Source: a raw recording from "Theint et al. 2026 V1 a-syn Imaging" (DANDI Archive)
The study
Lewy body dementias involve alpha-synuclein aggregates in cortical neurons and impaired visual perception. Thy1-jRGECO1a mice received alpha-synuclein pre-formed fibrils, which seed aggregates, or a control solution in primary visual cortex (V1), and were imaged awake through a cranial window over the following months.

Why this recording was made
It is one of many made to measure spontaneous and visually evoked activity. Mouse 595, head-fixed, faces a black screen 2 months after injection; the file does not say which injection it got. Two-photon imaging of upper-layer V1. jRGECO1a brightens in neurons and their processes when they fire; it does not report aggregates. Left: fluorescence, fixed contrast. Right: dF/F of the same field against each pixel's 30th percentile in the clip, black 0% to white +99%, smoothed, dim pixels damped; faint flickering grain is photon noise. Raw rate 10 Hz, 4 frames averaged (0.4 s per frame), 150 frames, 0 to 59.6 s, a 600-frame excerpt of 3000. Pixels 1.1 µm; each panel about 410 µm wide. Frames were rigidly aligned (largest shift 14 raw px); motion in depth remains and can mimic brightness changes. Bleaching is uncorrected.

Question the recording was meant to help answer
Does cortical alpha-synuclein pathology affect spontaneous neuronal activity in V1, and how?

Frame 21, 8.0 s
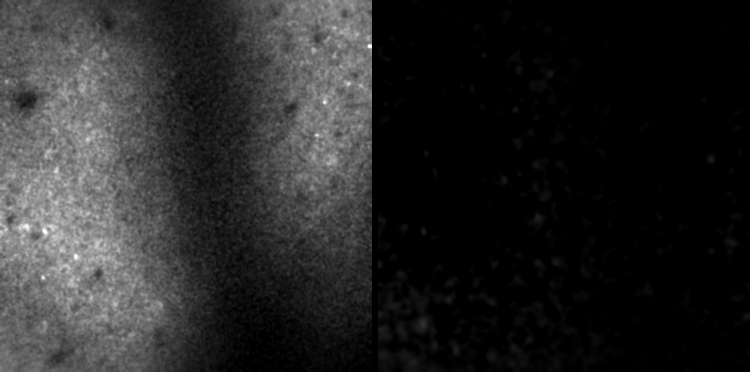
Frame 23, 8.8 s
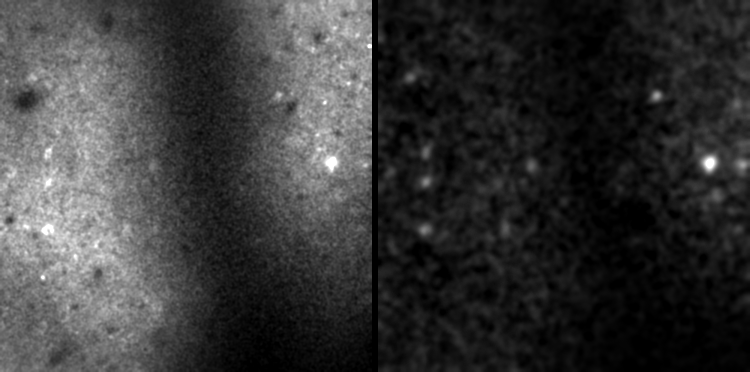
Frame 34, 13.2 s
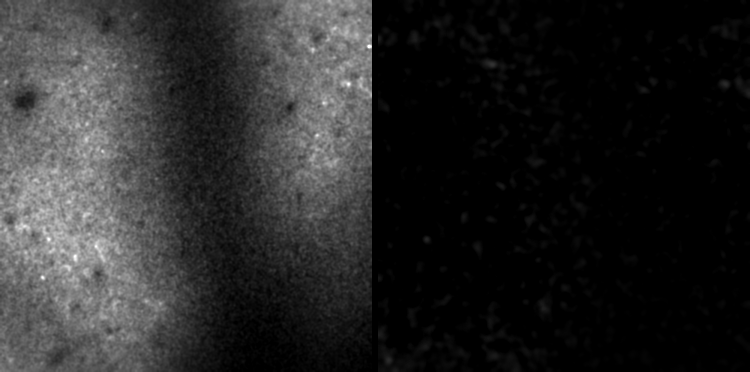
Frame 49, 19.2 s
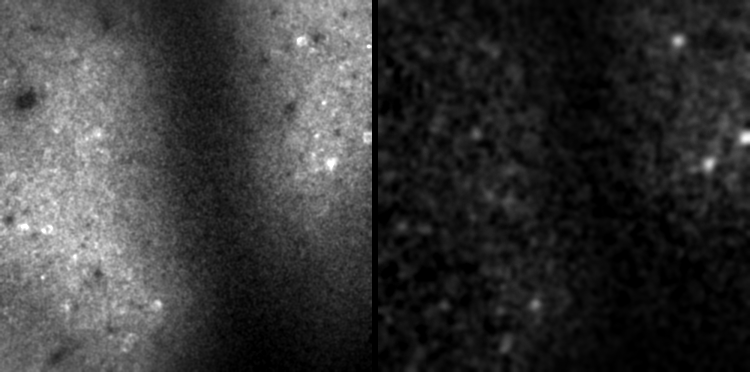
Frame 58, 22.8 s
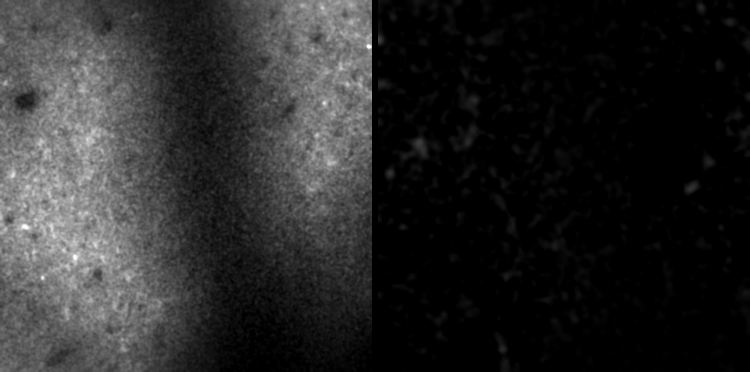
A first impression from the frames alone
A small left-hand group seems to re-form at about 5–9 s, 29–30 s and 45 s. Seen: at 28.8, 30.4 and 45.2 s all three positions are active. At 4.8 s the far-left and ring cells are bright, and at 6.8–8.8 s the upper-left and ring cells are. So the cell that stays bright from about 45 to 52 s had already fired in steady, focused tissue, as had at least three of the neurons in the 45.2 s group. This weakens the reading that movement merely revealed new cells. Known: V1 ensembles can recur spontaneously. Inference: these cells may share input or connections, and the movement-period bout may re-use an existing assembly.

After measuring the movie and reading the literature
Three visual-cortex cells sometimes brighten together
In one minute of rest, three neurons in a mouse's visual cortex lit up together in a few moments before and at the start of a movement-like image shift, more often than their own rates predict, but no more than the best of the many possible trios might by chance.

Missing first: no behavioural trace, only 600 of 3000 raw frames, no movie in which the same trio can be retested, and the trio does not pass correction for being one of 73,150 possible trios.

What is seen is real. The far-left cell (A), upper-left cell (B) and ring cell (C) are the same somata at every date, in tissue with no whole-pixel shift through frame 113. All three exceed 3 SD in 5 of 7 moments named or implied by the reader; at 8.8 s A and at 30.4 s C fall short. Before the shift there are 5 triple-active frames of 112, in 4 separate events, against 0.6–0.9 expected from the cells' rates (p 0.003 and 0.0003). B–C is the most correlated of 2,926 pairs (r 0.59). Focus, neuropil and population bursts do not explain this: removing them leaves BC 0.54, AB 0.42, AC 0.26. B–C and A–B also persist in 68 frames the reader did not use. B, the later persistent cell, had thus fired in steady focus.

The stronger reading, a distinct assembly re-used at movement, is weak. A trio this correlated appears by chance about 6% of the time. Four of five triple frames lie in one active stretch; with its mean removed the trio ranks 224th and is unremarkable (family-wise p 1.0). None of the 68 unused frames holds a triple event, and A–C is 0.07 there. Eight of A's 17 events occur without either partner, and after onset B continues alone. The other eight onset cells show no special earlier correlation. Tested without pre-selection, 16 of 22 cells bright at 44.8–45.2 s had been active earlier and 6 had not, while 37% of random positions pass the same test. So revealed cells are excluded for A, B and C only. Three of three other recordings hold more tightly linked trios.

I infer a likely B–C pairing with A as a loose partner, mainly through a shared slow state or input. Cause and wiring are untested. Averaging to 0.4 s hides firing order but cannot create the coincidence.

The gratings movie of this mouse covers the field but not A, nor C's plane. The treatment group is unknown, so nothing follows about alpha-synuclein.

The source paper could not be opened. Recurring spontaneous V1 ensembles are already published (PMC8376248), as are locomotion-responsive V1 cells in darkness (PMC5030095). Nothing counted here is new in kind; B outlasting its partners after the shift is a single-instance lead.

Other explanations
1. Focus or motion brightening all three: unlikely (5%) before frame 113. Masked focus index correlates only 0.14–0.25 with the cells and removing it changes r by 0.02 or less; an inert-looking bright spot gives 0.12–0.27, two dark round profiles between 0.01 and -0.29. From frame 114 focus similarity drops from about 0.80 to 0.69 and below, so later amplitudes are uncertain.
2. Global brightness or population bursts: not a full account; correlations survive.
3. One shared active stretch: leading component; A, B, C average 0.18–0.21 dF/F in frames 9–28 against about 0.05 elsewhere, and little distinctive remains without it.
4. Chance plus selection by eye (18%): family-wise p 0.06; no triple event on unused frames.
5. Locomotion, whisking or arousal driving state-tuned cells: cannot be tested; no behavioural data.
6. Movement merely reveals new cells: not true of A, B, C, which had 8–12 frames or more above 4 SD earlier. For the rest it is only partly excluded. My first count (11 of 11 onset cells active earlier) was circular because the cells had been chosen by earlier activity. Detecting cells from frames 113–114 alone gives 16 of 22 with an earlier frame above 4 SD, 6 of 22 without; but 37% of random tissue positions pass that test too. Using frame 113 alone, 12 of 16.

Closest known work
PMC8376248 (opened at passages), Long-term stability of cortical ensembles: nearest. Awake mouse V1 layer 2/3, spontaneous activity, co-active groups recurring within sessions and up to 46 days, tested against shuffles and compared with locomotion. Same: recurring spontaneous co-activation in V1. Differs: GCaMP6, long sessions, static blue screen, formal ensemble detection, no synuclein. Left as new here: only an untested single instance in which one member outlasts the others after a movement-like shift.
PMC8643497 (opened at passages): fibril-seeded mice, S1; pairwise correlation raised during whisking, unchanged when stationary. Differs: striatal seeding, S1, 9 months; the treatment of mouse 595 is unknown here.
PMC5030095 (opened at passages): in darkness 28% of V1 excitatory neurons are locomotion-responsive; supports the state rival. Differs: running measured, no recurring trio.
PMC11015011 (abstract only): V1 ensembles during visual stimuli.

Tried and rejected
- First focus index (whole-image similarity) correlated 0.32–0.41 with the cells and, with other covariates, cut AC to 0.08; it contained the cells, so I replaced it with one masking all active cells.
- Faster synchrony: subtracting running means (9–25 frames) leaves BC 0.34–0.46 but AB and AC only 0.12–0.23.
- Second half of the still period (frames 57–112): AB 0.48, BC 0.40, AC 0.11; frames 29–112 hold one triple coincidence, p 0.04–0.05.
- Within frames 1–28 alone, AB and AC are not above circular shift (p 0.31, 0.33); BC p 0.04.
- Whole onset group (11 pre-selected cells) as an assembly: mean r 0.093 vs 0.015 (p 0.002), carried by A, B, C; the other 8 give 0.032, p 0.25; its best earlier co-activation is 5 of 11 cells, p 0.35.
- "All 11 had fired earlier": withdrawn as circular.
- Gratings movie: uninformative because C is not in the plane.
- Effect of processing: four raw frames are averaged, so firing up to 0.4 s apart looks simultaneous and order is lost; averaging cannot make separate somata 86 µm apart repeat together. The clip is 600 of 3000 frames, so how often the trio recurs is unknown and one active stretch weighs heavily. Clipping limits C. Rigid alignment acted only as whole shifts; frames 117, 125–126 and 133–150 are displaced about 20 px across and 9 px down, which pushes A out of frame and makes the right-hand panel unreliable there; frames 1–113 are unaffected.

